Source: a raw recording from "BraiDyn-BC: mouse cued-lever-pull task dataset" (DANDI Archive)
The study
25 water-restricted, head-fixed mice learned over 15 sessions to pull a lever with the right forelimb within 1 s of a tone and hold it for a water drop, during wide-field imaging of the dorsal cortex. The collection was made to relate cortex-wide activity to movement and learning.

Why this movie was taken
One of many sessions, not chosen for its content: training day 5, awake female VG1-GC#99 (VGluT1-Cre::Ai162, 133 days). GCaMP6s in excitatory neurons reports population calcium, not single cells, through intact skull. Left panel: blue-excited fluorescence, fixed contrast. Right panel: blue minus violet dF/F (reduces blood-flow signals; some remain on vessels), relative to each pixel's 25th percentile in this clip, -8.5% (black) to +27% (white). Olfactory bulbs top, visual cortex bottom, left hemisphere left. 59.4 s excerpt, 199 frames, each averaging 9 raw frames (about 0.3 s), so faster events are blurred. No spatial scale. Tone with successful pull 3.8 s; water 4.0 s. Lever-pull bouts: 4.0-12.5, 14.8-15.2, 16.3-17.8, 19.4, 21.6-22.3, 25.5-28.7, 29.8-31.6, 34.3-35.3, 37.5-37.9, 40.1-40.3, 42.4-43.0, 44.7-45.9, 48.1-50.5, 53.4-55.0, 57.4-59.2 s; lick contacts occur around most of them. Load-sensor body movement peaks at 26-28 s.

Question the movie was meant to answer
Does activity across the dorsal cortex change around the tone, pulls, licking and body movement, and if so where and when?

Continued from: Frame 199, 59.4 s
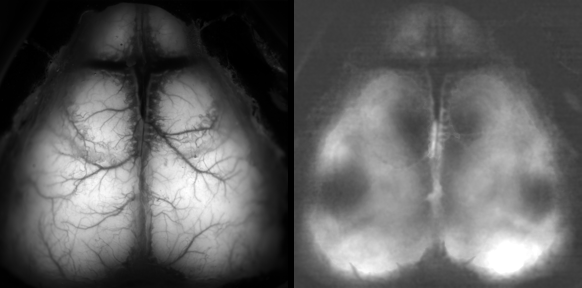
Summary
The dorsal cortex of this mouse cycles between quiet, a putative whisker network, broad motor-related activation and body feedback. Excitatory neurons in frontal motor cortex can drive movement, while somatosensory cortex receives its consequences; callosal and thalamic loops probably help engage both hemispheres. GCaMP6s reports these changes slowly.

Cortex was already active at 0 s, and paired barrel and medial frontal foci appeared at 2.4-3.3 s, before the tone. During the first pull (4.0-12.5 s), frontal, limb and visual areas rose; limb activity then persisted. Many later pulls repeated this, with broad activation at 22.2, 25.8 and 42.6 s. Limb areas often outlasted frontal ones, and cortex fell into deep quiet between pulls (24.0, 32.7, 39.3, 41.7 s). The whisker pair appeared shortly before or at about half of the pulls (14.1, 24.9, 33.9, 36.9, 48.0, 57.0 s), while others began from frontal, visual or hindlimb areas. Visual cortex peaked early in the first pull (4.5 s) and late in others (50.7, 58.8-59.4 s).

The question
The movie answers partly. Cortical activity clearly changes around pulls: widespread bilateral activation at 22.2 s gives way to quiet in the pause at 24.0 s, and face, forelimb and visual remnants outlast release at 35.7 s. Averaged over the 15 pulls, lateral frontal cortex peaks in the frame of onset, and limb somatosensory cortex 0.3-0.6 s later.

The separate causes stay unresolved. One tone, 0.2 s before pull and water, cannot isolate a cue response, and cortex was rising from 3.0 s. Licking accompanies most pulls. Sensorimotor activity was strong during the 26-28 s body-movement peak, but 2 s movement averages are too coarse to relate its fade to force. Brief brightening of the midline sinus at many pulls, and residual blood signal, also limit interpretation, and one session cannot show learning.

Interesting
1. Barrel and medial frontal cortex act as a pair that tends to alternate with limb cortex (22.2, 59.4 s), though both were raised at 8.1 s. Whisking may give way to limb action, perhaps with active suppression. The same alternation appears in two other sessions of this mouse, but there the pair rarely preceded pulls, so it is not a reliable prelude. I am fairly sure of the alternation, less of the areas. Whisker video, sensory mapping and silencing medial frontal cortex would test this.

2. Limb cortex is usually stronger in the right hemisphere (in almost nine of ten high-activity frames) although the right forelimb pulls; 49.8 s is an exception. Left-limb bracing could explain it, with moderate confidence. Limb cortex was nearly balanced between hemispheres in the same mouse on days 4 and 8, so uneven optical access is a less likely reason. Tracking both paws and swapping the pulling limb would test this.

3. The olfactory bulbs follow the cortex about 0.3-0.6 s late (correlation near 0.5), which is why they often look bright as cortex quiets (35.7, 41.4 s). The three other recordings examined show bulb signals lagging or matching the cortex in a similar way. Bulb output neurons in awake mice follow sniff timing [PMC3610170], so movement-linked sniffing is possible. A slow blood signal is not excluded, but the violet reference changes little in the bulbs. Confidence is low to moderate. Respiration recording, naris occlusion and a calcium-insensitive fluorophore control would help.

